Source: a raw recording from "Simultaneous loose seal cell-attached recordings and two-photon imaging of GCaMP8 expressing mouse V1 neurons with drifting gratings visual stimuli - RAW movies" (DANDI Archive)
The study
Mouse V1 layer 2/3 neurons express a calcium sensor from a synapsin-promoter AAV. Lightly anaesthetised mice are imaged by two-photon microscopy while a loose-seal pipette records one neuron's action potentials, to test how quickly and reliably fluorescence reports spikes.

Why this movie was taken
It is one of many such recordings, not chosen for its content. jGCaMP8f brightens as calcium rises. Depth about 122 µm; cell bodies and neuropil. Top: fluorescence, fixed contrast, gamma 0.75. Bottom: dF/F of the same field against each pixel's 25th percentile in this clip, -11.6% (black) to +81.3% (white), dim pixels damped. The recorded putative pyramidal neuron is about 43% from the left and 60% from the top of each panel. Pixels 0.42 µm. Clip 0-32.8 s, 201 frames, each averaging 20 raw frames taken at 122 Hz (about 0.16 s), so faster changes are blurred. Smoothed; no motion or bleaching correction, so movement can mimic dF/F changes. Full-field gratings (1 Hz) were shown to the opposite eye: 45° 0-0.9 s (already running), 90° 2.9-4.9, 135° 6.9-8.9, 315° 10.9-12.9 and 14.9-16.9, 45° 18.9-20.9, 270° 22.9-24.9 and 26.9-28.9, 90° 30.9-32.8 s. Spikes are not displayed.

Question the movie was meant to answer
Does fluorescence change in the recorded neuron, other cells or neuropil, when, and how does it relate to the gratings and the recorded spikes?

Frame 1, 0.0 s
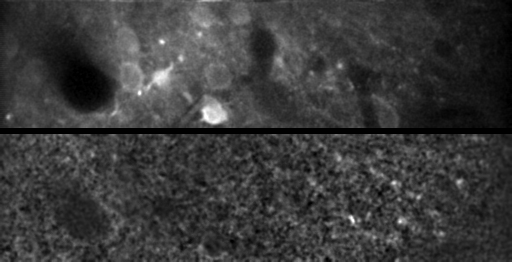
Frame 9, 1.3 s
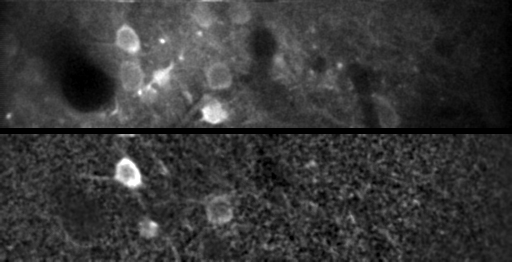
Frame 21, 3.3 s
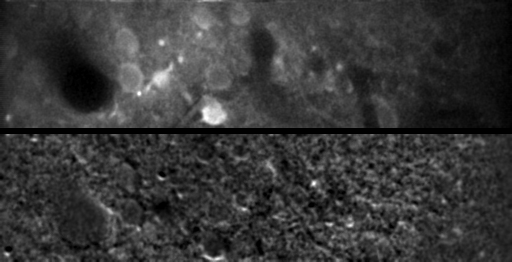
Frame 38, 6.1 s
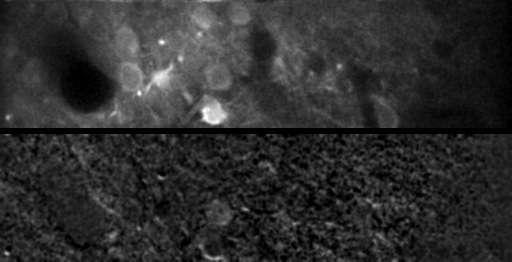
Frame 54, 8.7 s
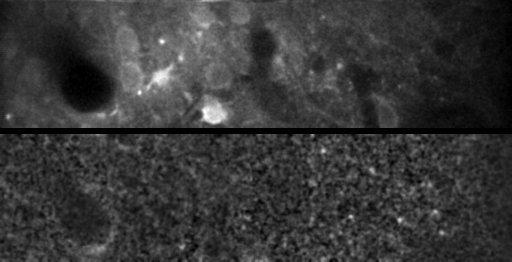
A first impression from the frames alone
The recorded neuron fires only in the gaps between gratings, while the neuropil around it rises during them. Seen: every clear soma transient (1.3, 1.8-2.0, 5.4-5.7, 9.5, 10.5-10.7, 17.4-17.5, 26.1-26.2, faintly 29.4 s) falls in a gap, and the soma is near baseline during gratings. The notes place all 48 logged spikes in gaps, with first spikes 0.2-1.0 s after offset, while average neuropil rises by several per cent during gratings. Known: cortical cells can be suppressed by stimuli or respond at offset. Inference: the cell is stimulus-suppressed and rebounds with variable delay, or anaesthetised up-states are released when drive stops. The variable latency and the bout 1.6 s after one offset (10.5 s) fit release from suppression better than a fixed-latency offset response.

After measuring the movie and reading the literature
A cortical neuron seen firing only between visual stimuli
In about a minute from two recordings, one mouse visual-cortex neuron was seen active only in the grey pauses between moving stripe patterns (9 of 17 pauses, 0 of 17 patterns), although the surrounding tissue brightened during the patterns; why is untested.

The decisive test, all trials of both 160 s recordings, could not be run here, and the second recording alone is not significant. Within the excerpts, the observation holds. The patched neuron in this field of lightly anaesthetised mouse V1 was active in 7 of 8 gaps and 0 of 9 gratings: all 11 spike bouts fall on grey screen. Fluorescence agrees, and neuropil is brighter during the grating in 7 of 7 complete trials. Motion is sub-pixel and the dark vessel hardly changes.

A useful new fact is that rec_15986845, from the same mouse, shows the same field moved by about 140 pixels. The neuron's image finds its best match there (r = 0.82; next best place 0.65) with the same displacement as the neuropil beside it, although some bright cells match poorly or moved differently. Unpatched there, it shows transients near 5.4, 28.0-28.4 and 29.4 s, all in gaps, but in only 2 of 9 gaps. Together: 9 of 17 gaps, 0 of 17 gratings, with all eight directions represented. Joint shift tests give 0.002 (free shift) to 0.009 (shift within the stimulus cycle). Taken singly, the cycle-shift values are 0.075 and 0.125. The cell was also chosen after viewing.

Other cells in this field are active during gratings, for example one at the left edge with all six rises there, so this is not a strict field-wide rule, though a weak bias towards gaps is not excluded. Patched cells in three of four other fields have spikes in both periods.

Mechanism is untested. Variable delays, late bouts and silent gaps argue against a simple offset response. But neuropil-corrected soma fluorescence is not lower in gratings than in quiet gaps; in the main clip it is slightly higher. A nearly silent cell cannot reveal inhibition. Neuropil is slightly raised at bouts, but the distant patch does not beat its trial-shift nulls, so up-state release is not established. Chance in an unresponsive, sparsely bursting cell remains possible at about 0.3.

Averaging and smoothing cannot have produced the logged spike times, though the excerpting could have favoured the pattern. In rec45 events of one spike may have been missed.

The source paper uses such recordings for calibration and counts only increases as responses. The nearest known work already shows grating-driven neuropil beside unreliable somata under light anaesthesia, and suppressed-by-contrast cells are known. What is left is one small-sample example, not a new phenomenon.

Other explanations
1. Chance alignment of clustered spontaneous bouts in a visually unresponsive cell. For: few independent bouts, post hoc choice, each clip alone 0.075 and 0.125 by cycle shift, 8 of 17 gaps silent. Against: joint 0.002-0.009. About 0.3.
2. Offset response. For: 7 of 8 main gaps have a first bout 0.2-1.0 s after offset (Rayleigh p 0.002). Against: variable, long delays, later bouts at 1.6-1.9 s; in rec45 rises at about 0.2, 0.6, 1.6 and 1.6 s and 7 of 9 gaps silent. About 0.13.
3. Up-state release when drive stops (a mechanism, compatible with the main reading). For: detrended neuropil 1.2-1.4 points higher at bouts. Against: near neuropil only just beats 7 trial-shift nulls (largest 0.94, and includes own dendrites); the distant patch (1.21) does NOT beat them (largest 1.35). Not established.
4. Motion, focus or light-leak artefact: under 0.02 (spikes are electrical, shifts under 0.75 px).
5. Field-wide gap preference. Mixed: detected events 15 of 24 (main) and 16 of 22 (rec45) in gaps including this neuron, roughly half elsewhere. Other cells here: over-vessel cell 4 gap, 2 grating; left-edge cell 0 gap, 6 grating rises; cell at 127 px one burst, and top cell one event, both in gaps; bright cell in rec45 in both. A weak field-wide bias is not excluded.

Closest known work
Nearest: PMC5519560 (opened): mouse L2/3 V1, gratings with grey intervals; neuropil responses stronger and more reliable than neighbouring somata, more so under light anaesthesia. Same: neuropil follows gratings while somata are unreliable. What is left as new: only the single-neuron example of spikes confined to gaps, with an imaged repeat.
PMC4712148 (opened): cites 5.4% suppressed-by-contrast cells in mouse LGN (Piscopo et al.) and the behaviour in V1 of behaving mice, but found none itself. Same response kind; different area or state.
PMC4338011 (opened): isoflurane raises spontaneous correlations in V1, visual stimulation breaks them. Population measure only.
PMC7092962 (opened): about half of V1 cells respond to gratings, fewest superficially; surround suppression offered as one reason; vessel dilation can give false negative dF/F (cannot remove logged spikes).
PMC6971207, PMC6098074, PMC8376248, all opened: familiar-stimulus suppression, surround suppression, spontaneous and evoked ensembles; related only.

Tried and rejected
Motion and light leak. Strict field-wide rule (other cells active in gratings). A somatic dip in gratings (none). Link to neuropil up-states (not established). A binomial on 48 spikes was not used: spikes within bouts are dependent. Processing: 20-frame averaging (0.16 s), smoothing, gamma and the percentile baseline could blur an onset by about 0.2 s or hide small events, but cannot move logged spikes; the nearest spike to a grating is at 22.8 s, about 0.1 s before onset. Excerpting CAN matter: each clip is about 33 s of 160 s, and the pattern may not hold in the rest. Out-of-focus light can add neuropil to the soma, which would mask a dip, not create gap bouts. Ten searches found no report of this.

